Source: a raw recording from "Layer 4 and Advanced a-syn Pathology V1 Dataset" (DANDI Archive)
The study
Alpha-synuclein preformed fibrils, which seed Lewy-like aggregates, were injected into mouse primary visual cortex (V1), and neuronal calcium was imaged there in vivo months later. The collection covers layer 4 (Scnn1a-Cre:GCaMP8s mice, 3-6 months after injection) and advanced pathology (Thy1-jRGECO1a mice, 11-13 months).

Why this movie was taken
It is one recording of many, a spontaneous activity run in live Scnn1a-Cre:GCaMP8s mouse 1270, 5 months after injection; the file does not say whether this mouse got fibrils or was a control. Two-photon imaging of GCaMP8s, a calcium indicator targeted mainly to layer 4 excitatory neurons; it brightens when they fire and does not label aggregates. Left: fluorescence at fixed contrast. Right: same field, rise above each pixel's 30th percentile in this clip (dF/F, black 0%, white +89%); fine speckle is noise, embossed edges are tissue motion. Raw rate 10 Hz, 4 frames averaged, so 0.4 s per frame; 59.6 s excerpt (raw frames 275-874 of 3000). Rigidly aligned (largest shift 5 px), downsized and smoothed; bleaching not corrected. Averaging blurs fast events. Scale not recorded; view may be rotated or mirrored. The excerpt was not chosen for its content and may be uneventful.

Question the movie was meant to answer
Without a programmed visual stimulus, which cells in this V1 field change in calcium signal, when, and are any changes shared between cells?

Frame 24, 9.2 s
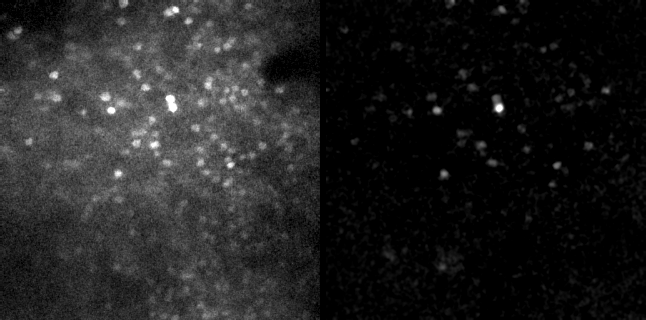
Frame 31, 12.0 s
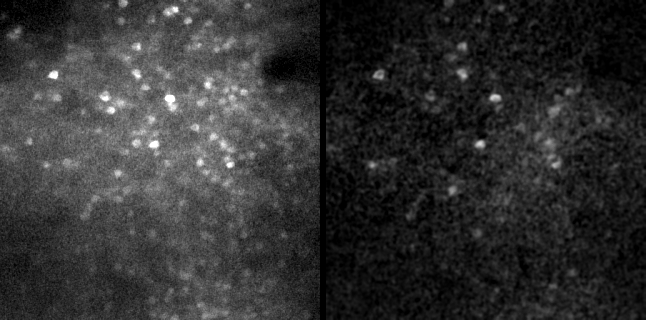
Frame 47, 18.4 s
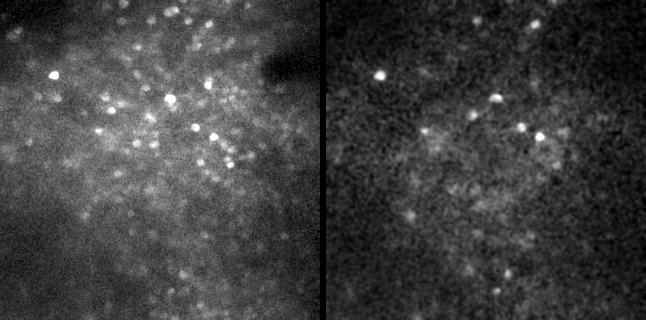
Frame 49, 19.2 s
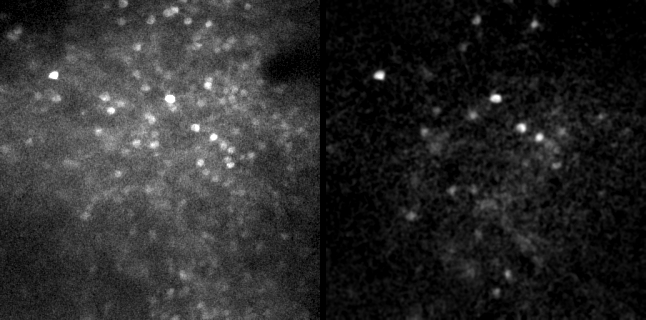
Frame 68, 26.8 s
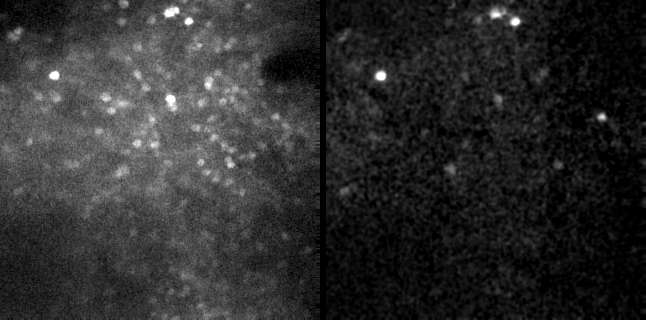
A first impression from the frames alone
A small local sub-group seems to light together at 9-12 s and again at 53-56 s. Seen: in the close-ups at 9.2 and 10.0 s, a soma above the usual first-set recruit and two somata above the central pair are modestly raised together. At 54.4 s three somata in matching positions are raised together while nearly everything else is dark, and two are still faint at 56.0 s. The recruit that fired beside them early and at 34.4 s is absent at 54.4 s. Inference: the larger set may consist of smaller modules that can be recruited separately, as expected from preferential recurrent links or a shared thalamic afferent. The notes treat the 53.2 s event as new recruitment and do not link it to this earlier group. Identity was matched by eye.

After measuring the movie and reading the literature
Two cells fire together twice, third barely
In a one-minute recording of mouse visual cortex, two of the three small neurons noted really did brighten together twice, but the third joined only faintly and the supposedly excluded neighbour fired at the start of the second event, so a separate three-cell module is not shown.

Layer 4 neurons in visual cortex keep firing without a programmed stimulus, and groups sometimes fire together. The first reader saw three small neurons light together at 9-12 s and again at 53-56 s, and proposed a module recruited separately from its neighbour. Two of the three cells repeat clearly; the module is not supported. Its cause, and the photostimulation test, are untested.

The cells are real and correctly matched: separate, stable cell bodies in the fluorescence at both times, with residual shifts of at most half a pixel.

Cells A and B share events at frames 30-32 and 134-137. None of 131 time shifts of one trace reproduces this overlap, and it survives changes in cell outline and background subtraction. But only two events are shared. Across the field, five of 5,990 pairs fire together in both windows at the strict threshold, as many as shuffling gives. One of the other four is B with the recruit D, the cell said to be left out. Looser thresholds give about three times the shuffled count, so activity is shared more widely.

Cell C fits poorly. It is active mainly before and early in the first window and fades as B peaks. Later it rises before A and B, then flickers for one frame, 54.4 s, the one the reader saw. Its correlation with B is average for the distance and vanishes after slow drift is removed, although its correlation with A beats time shifts. Joint three-cell events appear only at relaxed thresholds; weak artificial events are also missed at the strict one, so that zero is not decisive.

The recruit is dark at 54.4 s but fired 0.8-1.2 s earlier, at frames 134-135, in the same event. This is not light from A, which stays bright after D fades. Nine cell regions rose clearly then, some far away. D is more tightly tied to C than C is to A or B, which cuts across the proposed grouping.

Averaging four raw frames blurs the order of firing below 0.4 s, the plane cuts out of-plane partners, and one minute of a five-minute run gives two events. None would create A and B's brightening. Late dimming probably exaggerates how empty the field looks (inference).

Repeated local triples exceed the shuffle maximum in two of five movies, so local structure may exist, but this triple is no good example. The same cells could not be retested. Recurring groups in spontaneous V1 activity are established. Treatment is unknown, so nothing here bears on fibrils. The likeliest account is ordinary sparse activity with some shared drive.

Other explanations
1. Separately recruited A-B-C module (about 5%). For: three raised somata at 54.4 s; A-B-C joint in both windows at 2.5 SD; A-C above its shifts. Against: C's different timing, chance-level B-C correlation, D firing at 134-135 and pairing with B in both windows.
2. A real functional A-B pair, linked or sharing input (about 20%). For: 0 of 131 shifts; top mutual partners; survives removal of either window. Against: two shared events only; 0.20 without both windows; 11% of distance-matched pairs higher; pair picked after seeing it.
3. Motion, focus or display artefact (about 3%). Against: cells brighten in the fluorescence panel and residual shifts are at most 0.5 px. Late dimming (field mean 98.3 counts in the first 10 frames, 82.7 in the last 10) with a fixed 30th-percentile baseline probably makes the scene at 54.4 s look emptier than it is (inference).
4. Mis-identified cells (about 2%). Against: same positions in fluorescence.

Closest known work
Nearest: PMC8376248 (opened, passages): ensembles in spontaneous activity of mouse V1 layer 2/3, tested by circular-shift coactivity, some stable and some transient. Same: recurring co-active groups in spontaneous V1 activity. Differs: layer 2/3, multi-session, statistically defined ensembles, no fibril study. Left as new: nothing established; only an unproven layer 4 pair.
PMC8643497 (opened, passages): after striatal fibril seeding, S1 layer 2/3 pair correlations rose during whisking, not in stationary epochs. Differs: S1, groups known, no modules.
PMC11981947 (opened, passages): like-to-like wiring in mouse visual cortex, layer 4 included in the tests. Same: the proposed mechanism. Differs: no spontaneous recruitment.
PMC10774145 (not opened, abstract opening): ensemble photostimulation in V1.

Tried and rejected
Same-cell test in other mouse-1270 movies: different field.
Motion artefact: residual shifts at most 0.5 px.
Bleed from A as the source of D's late event: rejected by timing and mirror control.
ROI size or neuropil setting as the source of A-B: six settings give 0.56-0.59; B-C does vary, 0.20-0.38, highest with no neuropil subtraction.
Strict three-cell detection as a decisive negative: rejected, weak spike-ins are missed (one of two recovered).
My earlier reading that sharing both windows makes A-B rare: rejected, 5 pairs against 4.5 by chance.
Repeated local pairs as proof of local modules: pairs at least 100 px apart show them too (0.078 v 0.120).
rec_16239391 not opened.

